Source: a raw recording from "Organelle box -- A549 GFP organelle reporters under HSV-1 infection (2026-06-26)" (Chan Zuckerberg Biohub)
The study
Live A549 human lung adenocarcinoma cells, each well carrying one GFP-tagged organelle marker (NPM1, H2BC21, SLC3A2, ACTB, G3BP1 or CLTA), are left uninfected or infected with mCherry-tagged herpes simplex virus 1 at MOI 3 and imaged on a spinning-disk confocal.

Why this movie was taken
It is one infected field from a collection recording organelle reporters with and without infection; for this marker there are 32 infected fields (wells B6, C6) and 9 uninfected ones (A6). It was not chosen for what it shows. Top left: GFP-tagged CLTA, a marker for clathrin-coated vesicles, as a maximum projection that may not span the cells' whole depth. Top right: label-free phase, one plane. Bottom left: the virus's mCherry, which fills infected cells, one plane. Bottom right: Hoechst (DNA), one plane. There are 7 frames, at 0, 3, 6, 9, 12, 15 and 18 h after virus was added; cells can move, divide or detach unseen between them. Scale 0.352 µm per pixel. Fluorescence has fixed contrast and gamma 0.7, and can saturate; bleaching, drift and focus are uncorrected.

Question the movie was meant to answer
Do the clathrin marker, cell shape, nuclear DNA stain and viral mCherry signal change over 18 h after virus addition, and if so how, when and in which cells?

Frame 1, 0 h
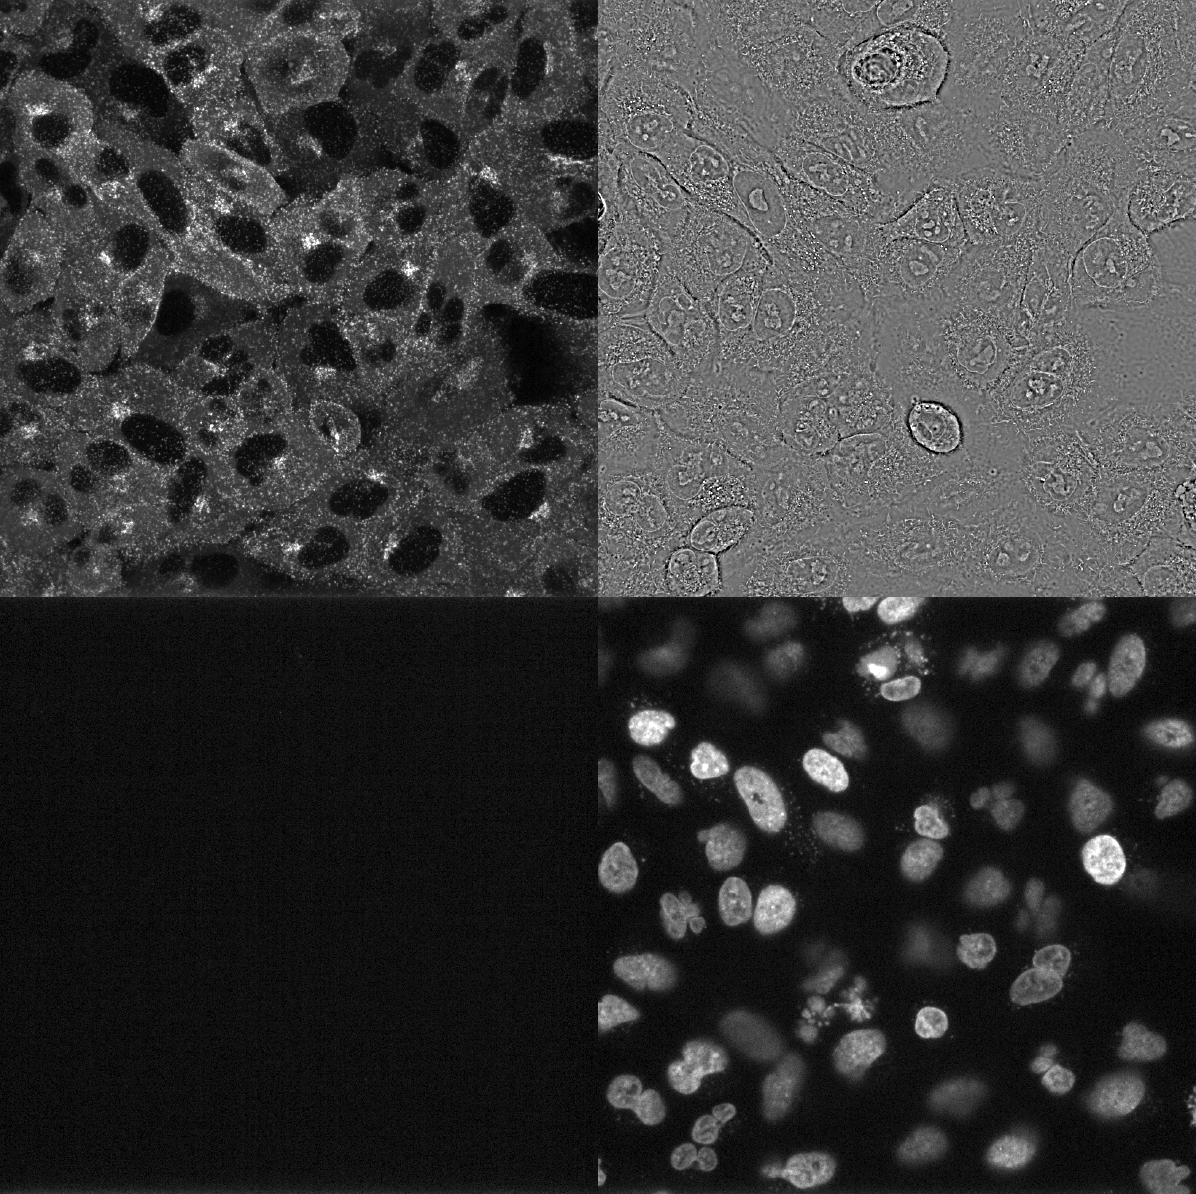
These A549 lung epithelial cells are running ordinary clathrin traffic before any visible viral gene expression. Clathrin light chain A binds heavy chain in triskelia, which coat budding vesicles: AP-2 recruits them at the plasma membrane for endocytosis, and AP-1 and GGA adaptors recruit them at the trans-Golgi network (TGN) and endosomes. CLTA fits that pattern here, with fine puncta scattered through the cells, brighter clusters beside many nuclei that are probably TGN and recycling endosomes, and a diffuse cytosolic pool outlining dark nuclei.

HSV-1 will test this system. In other work, capsids dock at nuclear pores, viral DNA replicates in the nucleus and displaces host chromatin, and new capsids acquire their envelope from TGN- or endosome-derived membranes, partly supplied by endocytosis.

No cell shows mCherry above background, as expected before viral proteins have been made. The cells are mostly flat and spread in a nearly continuous layer, with visible nucleoli. The culture is not uniform, though: several cells carry lobed or fragmented nuclei, one small cell is rounded, and a large vacuolated cell contains intensely condensed DNA and may be dying or have engulfed another. Because these defects are present at 0 h, similar nuclei seen later cannot automatically be blamed on the virus.

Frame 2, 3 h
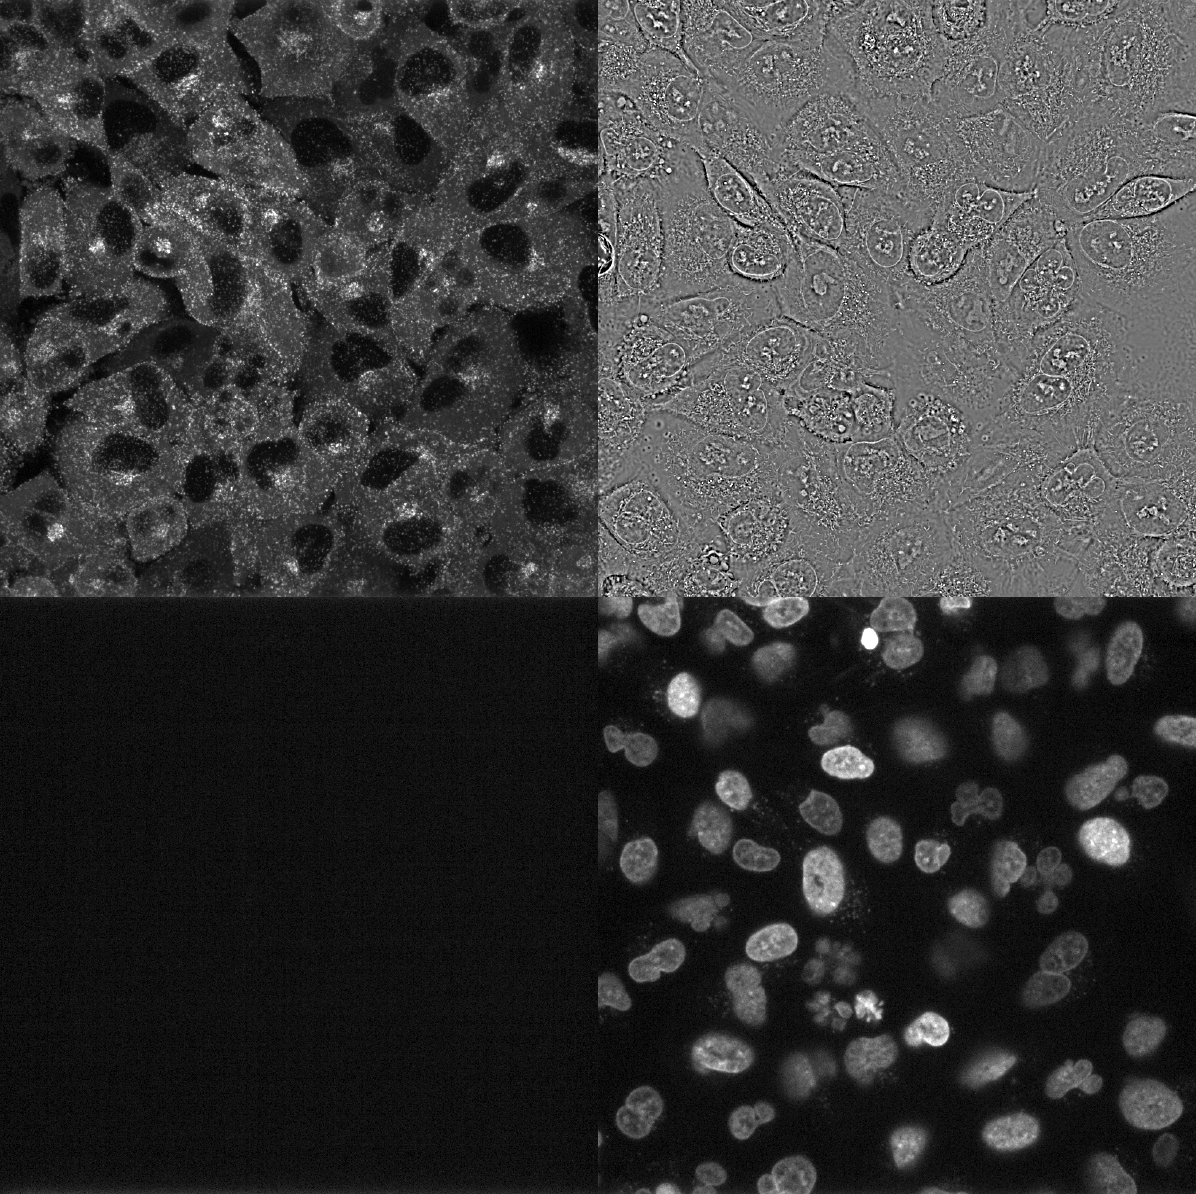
The cells remain in a phase without detectable viral mCherry, so the virus is either still at entry or early expression, or not yet making enough tagged protein to see. In other work, HSV-1 can reach the nucleus and start immediate-early transcription by 3 h, so a dark channel does not mean uninfected cells.

Clathrin traffic looks intact. CLTA still marks dispersed puncta and juxtanuclear clusters, probably TGN and endosomes, with no consistent loss or redistribution.

The cells may already be thickening slightly. Their edges, nuclei and granules stand out more in phase, although they still cover about as much area as at 0 h. Two other infected fields sharpen in the same way over these 3 h and two uninfected fields hardly do, so an early response to the inoculum is possible; focus could still contribute. Nuclei have shifted as the cells moved, but most keep textured chromatin and nucleoli.

The small rounded cell has apparently spread, so its rounding was not terminal. The vacuolated cell also looks flatter, and a compact, very bright DNA body lies beside two intact nuclei, which favors an engulfed or adhering dead-cell remnant over death of the host. Fragmented nuclei persist, consistent with a pre-existing defect.

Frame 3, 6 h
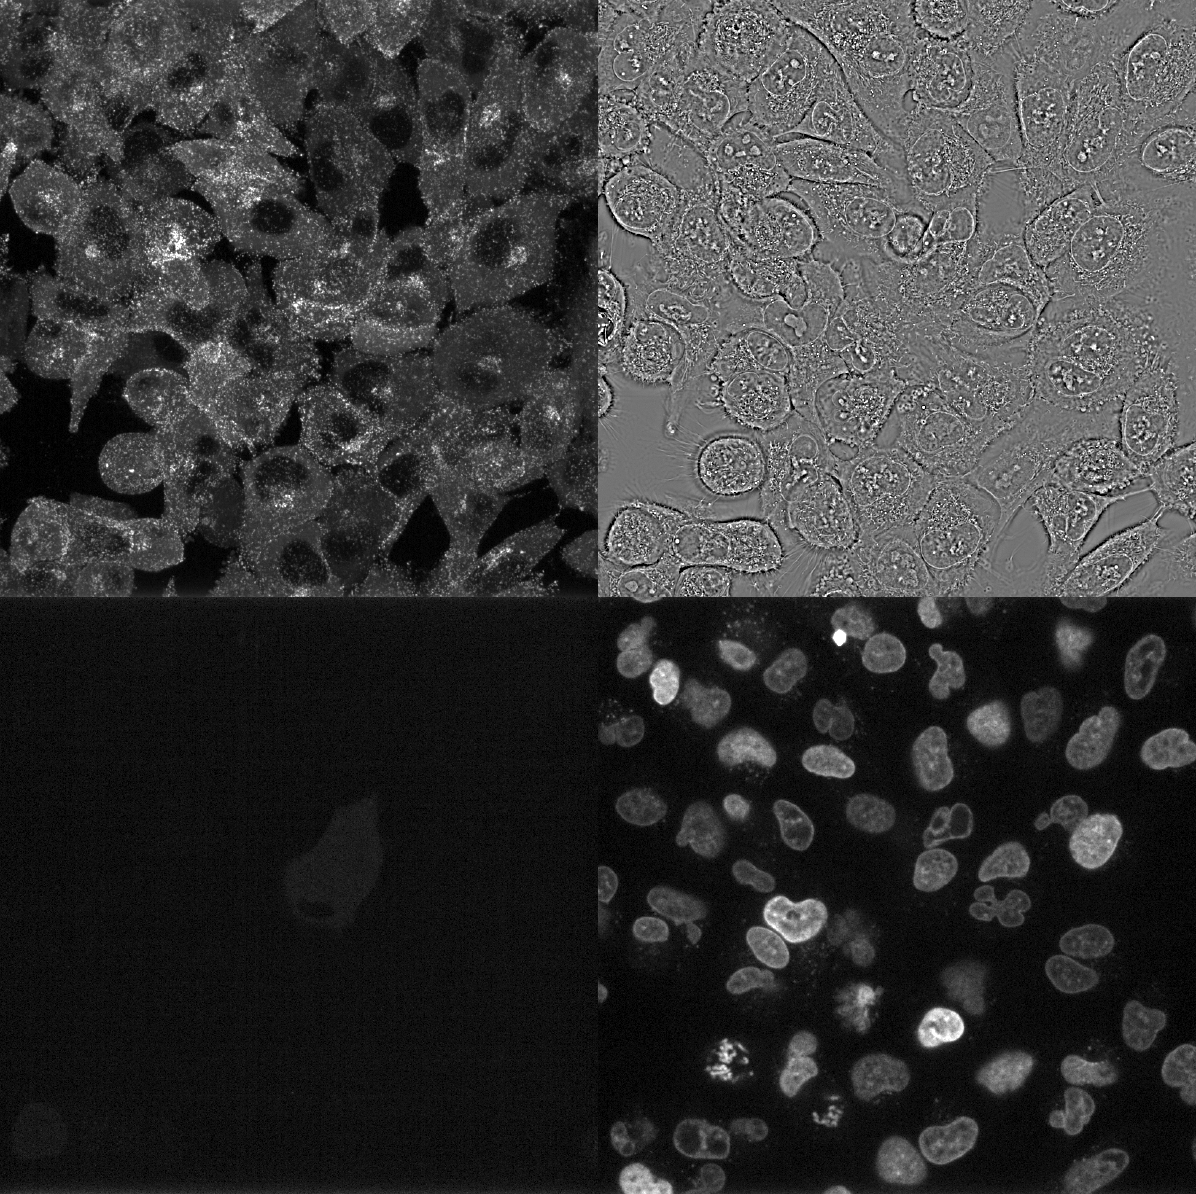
Viral protein production has become detectable, but only barely and in few cells. One cell near the centre and a rounder one near the lower left now have faint mCherry above background, and a cell beside the latter may hold a trace. The central cell's signal spans two nuclei. One is textured; the other is lobed, with DNA confined to rims around dark interiors, as expected if viral replication compartments push host chromatin outward. Lobed nuclei predate expression, so this one cell is ambiguous. Across the field, though, about one nucleus in fourteen is now hollow, almost all in mCherry-dark cells, against none at 0 and 3 h and none in two uninfected fields, which favours early infection below detection.

Cell division probably continues: a newly rounded, mCherry-dark cell with thin retraction fibres contains scattered, condensed chromosomes, suggesting prometaphase rather than viral rounding. A second nearby DNA cluster may also be mitotic.

Clathrin puncta persist, with no distinctive change in the mCherry-positive cells, though fewer compact juxtanuclear clusters stand out.

Some mCherry-dark cells have retracted, and the layer's cover has fallen from about 98% to 91%. Uninfected layers gain cover over the same hours, so early loss of adhesion caused by the infection is more likely than ordinary motility.

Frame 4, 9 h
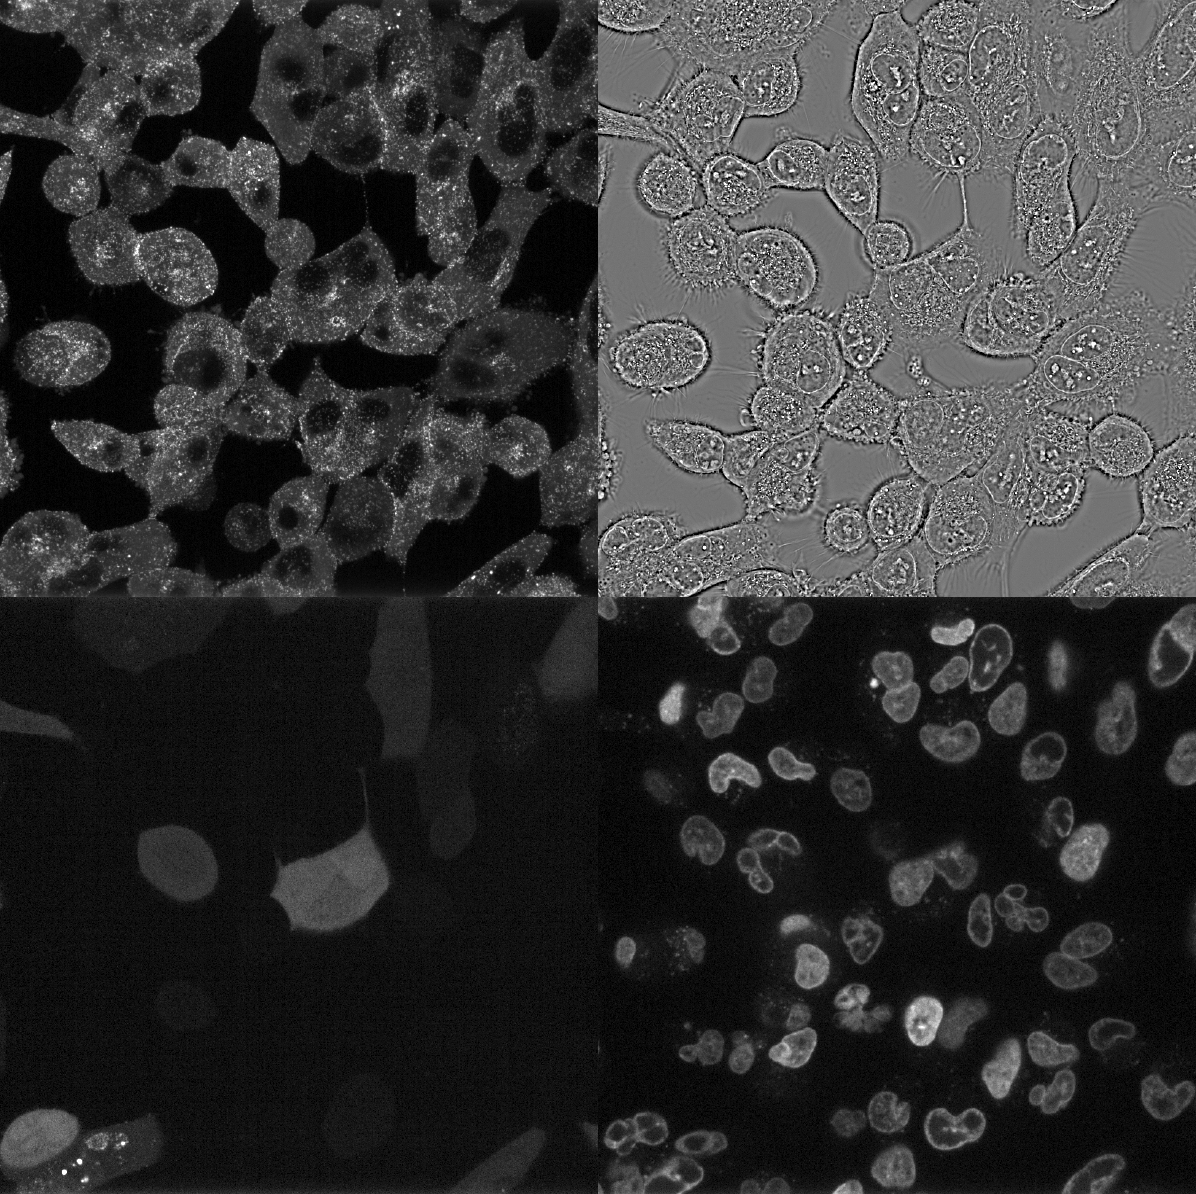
Viral gene expression is now spreading unevenly through the culture, and the cell sheet is breaking apart. About fifteen cells, some very dim, show mCherry, holding roughly a third of the nuclei, and the central cell is about five times brighter than at 6 h. In other work, onset of HSV-1 expression varies by more than 3 h between cells in a common infection protocol (PMC5671993), so different entry times and genome doses could explain the stagger.

Retraction is far more widespread: cell cover falls from about 91% to 72%, some cells have rounded up, and fine retraction fibres trail from their edges. Uninfected layers do not open like this, so infection is the likely cause. Many retracting cells remain mCherry-dark and may be infected below detection.

About three nuclei in ten now have DNA confined to rims around dark interiors, consistent with replication compartments; a few belong to mCherry-dark cells. The brightest central cell has one nucleus still textured and one lobed with dark interiors.

CLTA puncta keep their density, while compact juxtanuclear clusters are about half as numerous as at 3 h, in positive and dark cells alike; rounding may contribute. One positive cell carries bright mCherry granules of unknown identity, and another shows fainter ones. The prometaphase cell's outcome is unresolved.

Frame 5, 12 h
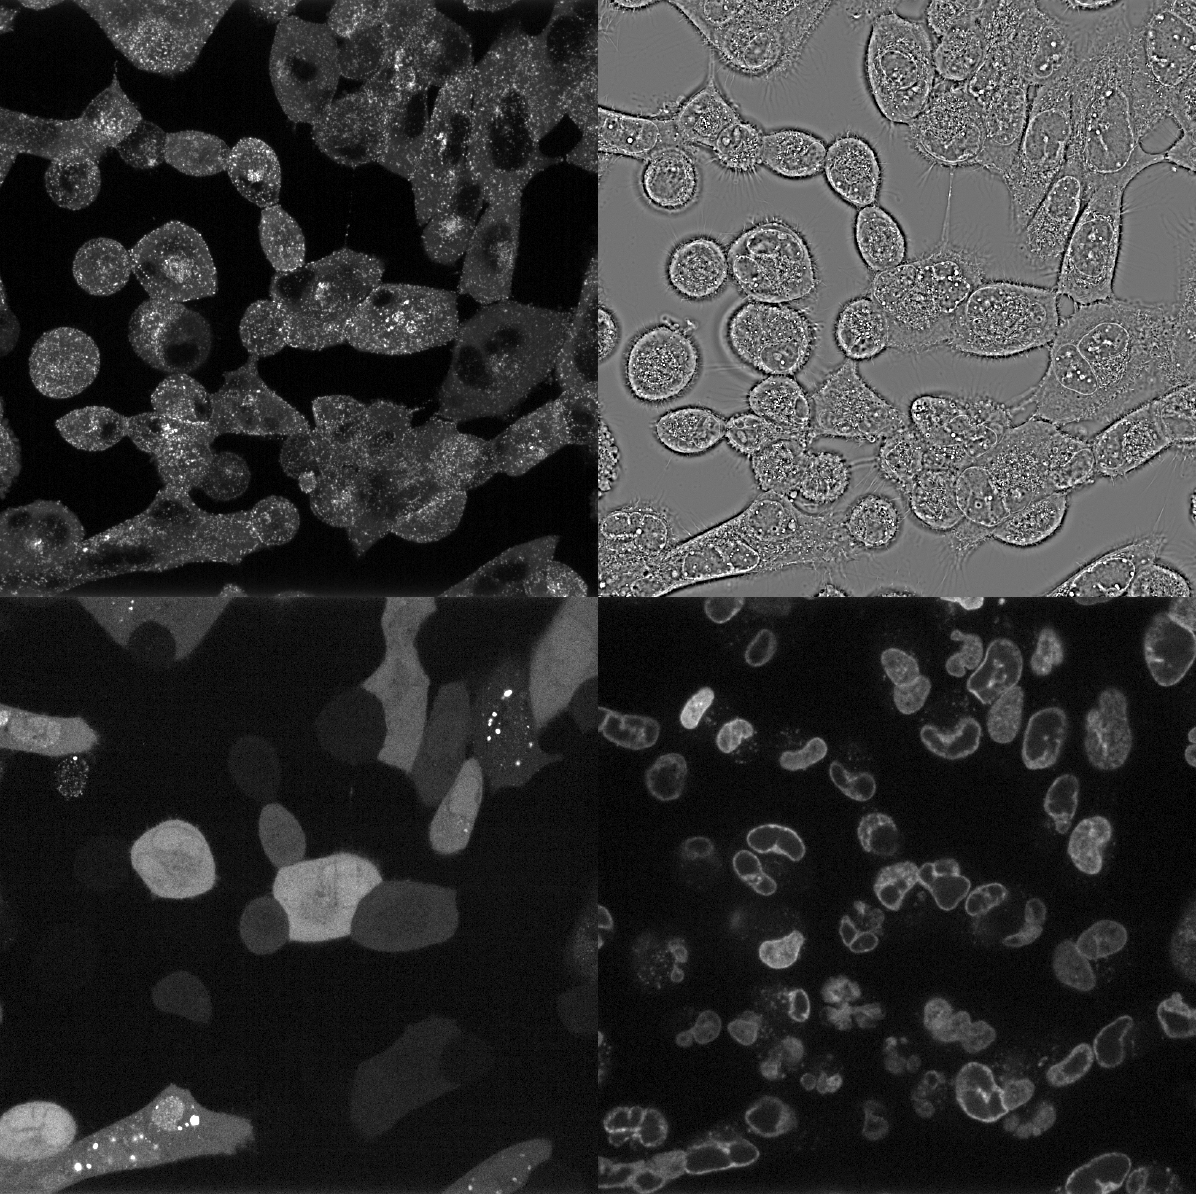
Viral expression is accelerating within cells and appearing in new ones: just under thirty cells, holding about half of the nuclei, are now mCherry-positive. The central cell has roughly doubled in brightness, and the oval cell to its left has risen more than fourfold. Several dimmer cells touch the central cell. They could be late starters from the original inoculum or newly infected neighbours, and the frames cannot separate these.

Host chromatin is being displaced. The central cell's second nucleus, textured at 9 h, now contains dark spaces, and the oval cell's lobed nucleus has larger dark interiors with DNA at the rim. In the oval cell, mCherry is slightly enriched over those DNA-poor lobes. All this fits expanding replication compartments, and about half of the nuclei are now hollow.

CLTA puncta persist. The central and oval cells show conspicuous juxtanuclear clusters, but across the field compact clusters remain about half as common as at 3 h, so the weakening at 9 h was sustained. In other work the Golgi compacts before it fragments late in HSV-1 infection (PMC7948757), so these two cells could be in the compact stage; CLTA alone cannot show that.

Retraction has progressed, with cover down to about 63%, but rounding does not track mCherry: some dark cells are round, while the granule-bearing positive cell is spread. Similar bright granules now appear in other cells, possibly lysosomal mCherry or viral protein aggregates.

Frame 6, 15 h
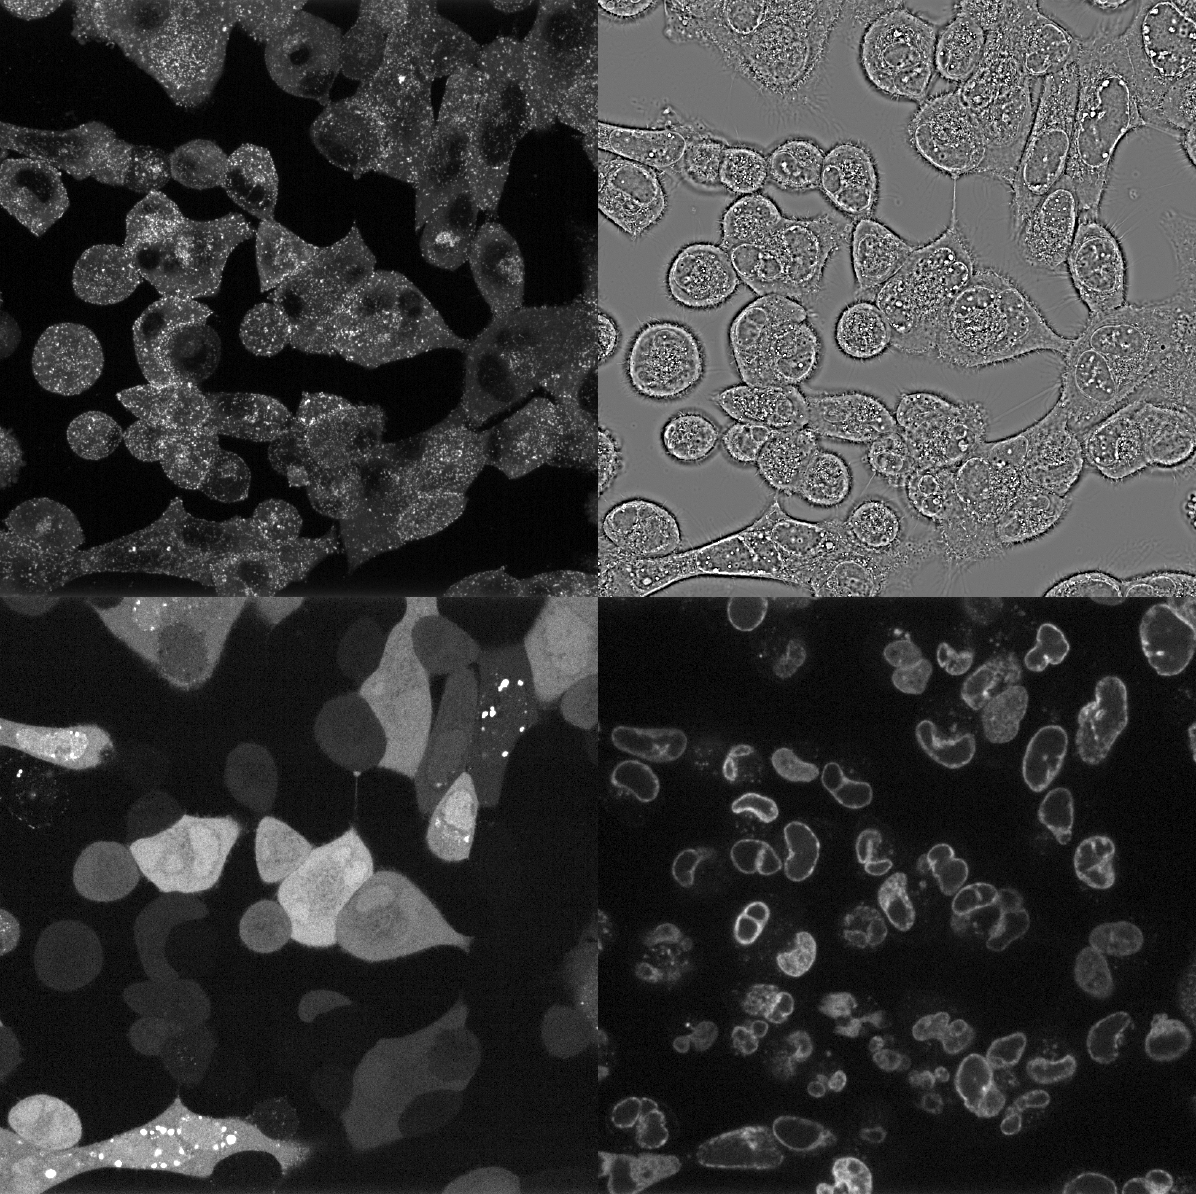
Viral expression now reaches most of the culture: nearly fifty cells, holding about three quarters of the nuclei, are mCherry-positive. Late starters gain most in proportion: the central cell's neighbours rise about threefold and the round cell left of the oval cell about ninefold. The central and oval cells are still accumulating too, up about 1.6-fold, so expression has not yet levelled off. Several rounded cells that were dark or barely positive at 12 h are now dimly positive, supporting the earlier idea that some retracting cells were infected below detection.

Rounding is partly reversible even during strong expression, since the oval cell has become angular and the central cell's right neighbour has extended a tapered process. Cover stops falling.

More nuclei are hollow, with DNA confined to rims and septa. In the right neighbour, as in the central and oval cells, mCherry is enriched over parts of the nucleus that are poor in DNA, possibly replication compartments, though the tagged protein is unspecified.

The central cell's CLTA cluster has dispersed into scattered puncta, whereas the oval cell keeps a cluster beside its nuclei, as do two elongated cells nearby. In other work, Golgi fragmentation follows compaction late in HSV-1 infection (PMC7948757), so viral breakup of the TGN is plausible in the central cell, but respreading could also do this.

